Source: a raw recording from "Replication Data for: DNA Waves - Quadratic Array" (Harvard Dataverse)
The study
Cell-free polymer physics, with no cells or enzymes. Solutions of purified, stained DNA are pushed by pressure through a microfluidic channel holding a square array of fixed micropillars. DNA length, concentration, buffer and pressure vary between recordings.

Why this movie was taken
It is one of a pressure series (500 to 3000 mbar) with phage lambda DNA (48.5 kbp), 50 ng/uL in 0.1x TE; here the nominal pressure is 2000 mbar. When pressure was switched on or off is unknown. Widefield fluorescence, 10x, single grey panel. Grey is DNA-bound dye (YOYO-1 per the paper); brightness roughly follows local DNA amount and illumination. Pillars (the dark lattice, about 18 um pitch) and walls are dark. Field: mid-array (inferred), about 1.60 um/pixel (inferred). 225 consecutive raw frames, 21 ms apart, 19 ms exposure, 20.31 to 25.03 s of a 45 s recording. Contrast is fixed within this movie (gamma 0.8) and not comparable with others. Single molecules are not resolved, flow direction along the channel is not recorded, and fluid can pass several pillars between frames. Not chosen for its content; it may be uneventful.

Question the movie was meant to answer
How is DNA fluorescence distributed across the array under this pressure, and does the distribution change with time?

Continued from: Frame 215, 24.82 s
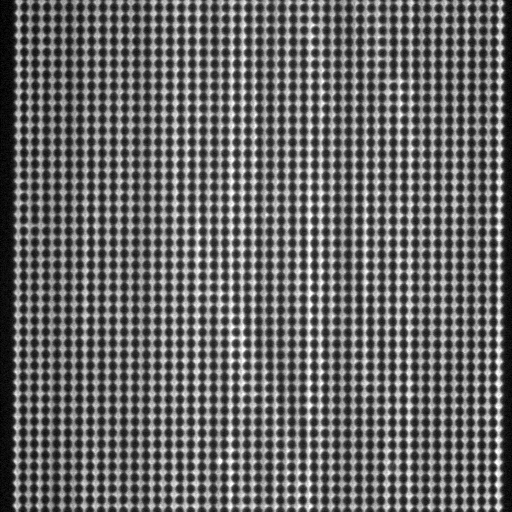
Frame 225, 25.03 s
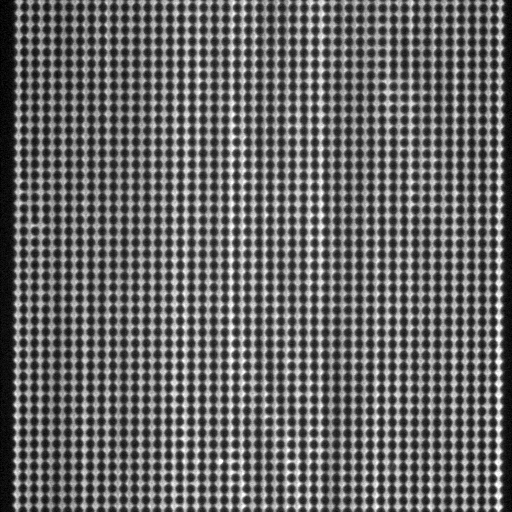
DNA-rich fluid is renewed again along mid-channel while its path moves toward the bright wall. The 24.82 s streak survives mainly in the far half at 24.86 s and loses contrast by 24.88 s. DNA then brightens the spot's end at 24.92 s and the middle by 24.97 s. By 24.99 s the brightest near-half lane lies about two lanes closer to the bright wall, and by 25.03 s DNA there is brightest toward the far end. Beside it a narrow DNA-poor parcel passes from the spot's half at 24.97 s to the far end by 25.01 s. Both fit transport away from the spot.

An oblique poor band meanwhile creeps about three lanes toward the bright wall between 24.90 and 25.03 s, again far slower than the streaks.

The bright-wall path and the far patch both strengthen by 24.88 s. The path has faded by 25.03 s, yet the patch is still large. Its size therefore does not simply follow that path; local retention or sideways slip probably contributes.

The DNA-poor strip is clear again. Over these 4.7 s, fast streaks and slow oblique bands recur irregularly, without a regular channel-wide wave or net build-up. Uneven inflow can explain the streaks, while the bands more likely reflect elastic steering or retention.

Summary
Pressure drives a crowded solution of lambda DNA coils through fixed pillars at roughly 13 mm/s, away from the fixed spot's end. Companion recordings at 500-1500 mbar move the same way at proportionally lower speeds, so aliasing is unlikely. Coils meet a new pillar about every 1.4 ms and should be strongly stretched, although none is resolved. DNA fills the array throughout, but its distribution never settles. In the lanes, DNA-rich and DNA-poor streaks are swept across the field in about 0.06 s and replaced (20.65-20.71, 24.12-24.19, 24.59-24.65 s); their length partly reflects smearing during each exposure. Some parcels are many lanes wide: a rich one at 23.49-23.53 s and a poor one on the bright-wall side at 23.87-23.93 s. A second, slower pattern lies in the gaps between successive pillars: oblique rich and poor bands, all tilted the same way, creep toward the bright wall at about 0.3 mm/s and outlast the fluid passing through (20.37-20.52, 23.22-23.37, 24.46-24.59 s). The bright wall lane and spot persist.

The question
DNA is spread across the full array but unevenly, mainly in streaks parallel to the channel axis crossed in places by oblique bands. The pattern changes continually, without net build-up or clearing and without a regular channel-wide wave. Compare 20.44 s (oblique band), 23.51 s (broad rich parcel), 23.91 s (broad depletion), 24.52 s (oblique band) and 25.03 s (rich paths shifted). The movie answers the descriptive question clearly, for these 4.7 s and in relative brightness. The cause is only partly answered: uneven upstream supply is enough for the fast streaks and broad parcels, but passive transport cannot explain bands that stay while fluid is renewed. Elastic stress is the likely reason, not a demonstrated one, and there is no dilute control here.

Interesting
1. Oblique bands recur between the spot's path and mid-channel and at the far corner, creeping at a small fraction of the streak speed. At 500 mbar slanted patterns ride with the flow instead. In other square arrays at higher DNA concentration, ordered waves form as DNA builds up and is shed between pillars (PMC10893274); these bands may be a weak, irregular form. The slow drift is well supported, its elastic cause is probable. Test: repeat with dilute or shorter DNA at matched speed, and view single gaps at high magnification.

2. Broad rich and poor parcels cross many lanes at the streak speed (23.49-23.53, 23.87-23.93 s). Irregular inflow is the simplest cause, but upstream instability could produce it. The events are certain, their source is not. Test: image the inlet and mid-array together.

3. A DNA-poor strip beside mid-channel averages about 15% dimmer than its neighbours, with brief partial refills. The same lanes are not poor at 1500 mbar, so illumination is unlikely to cause it. Confidence in the strip is high, in its cause low. Test: map velocity and flat-field-corrected concentration, then reverse the flow.

4. Bright gaps in the far patch lie along the same tilt as the bands, and their number grows and shrinks (24.33, 24.82 s) around a persistent set. Altered pillars or adhered DNA may anchor a band there; this is a guess. Test: flush with DNA-free buffer and inspect the pillars.

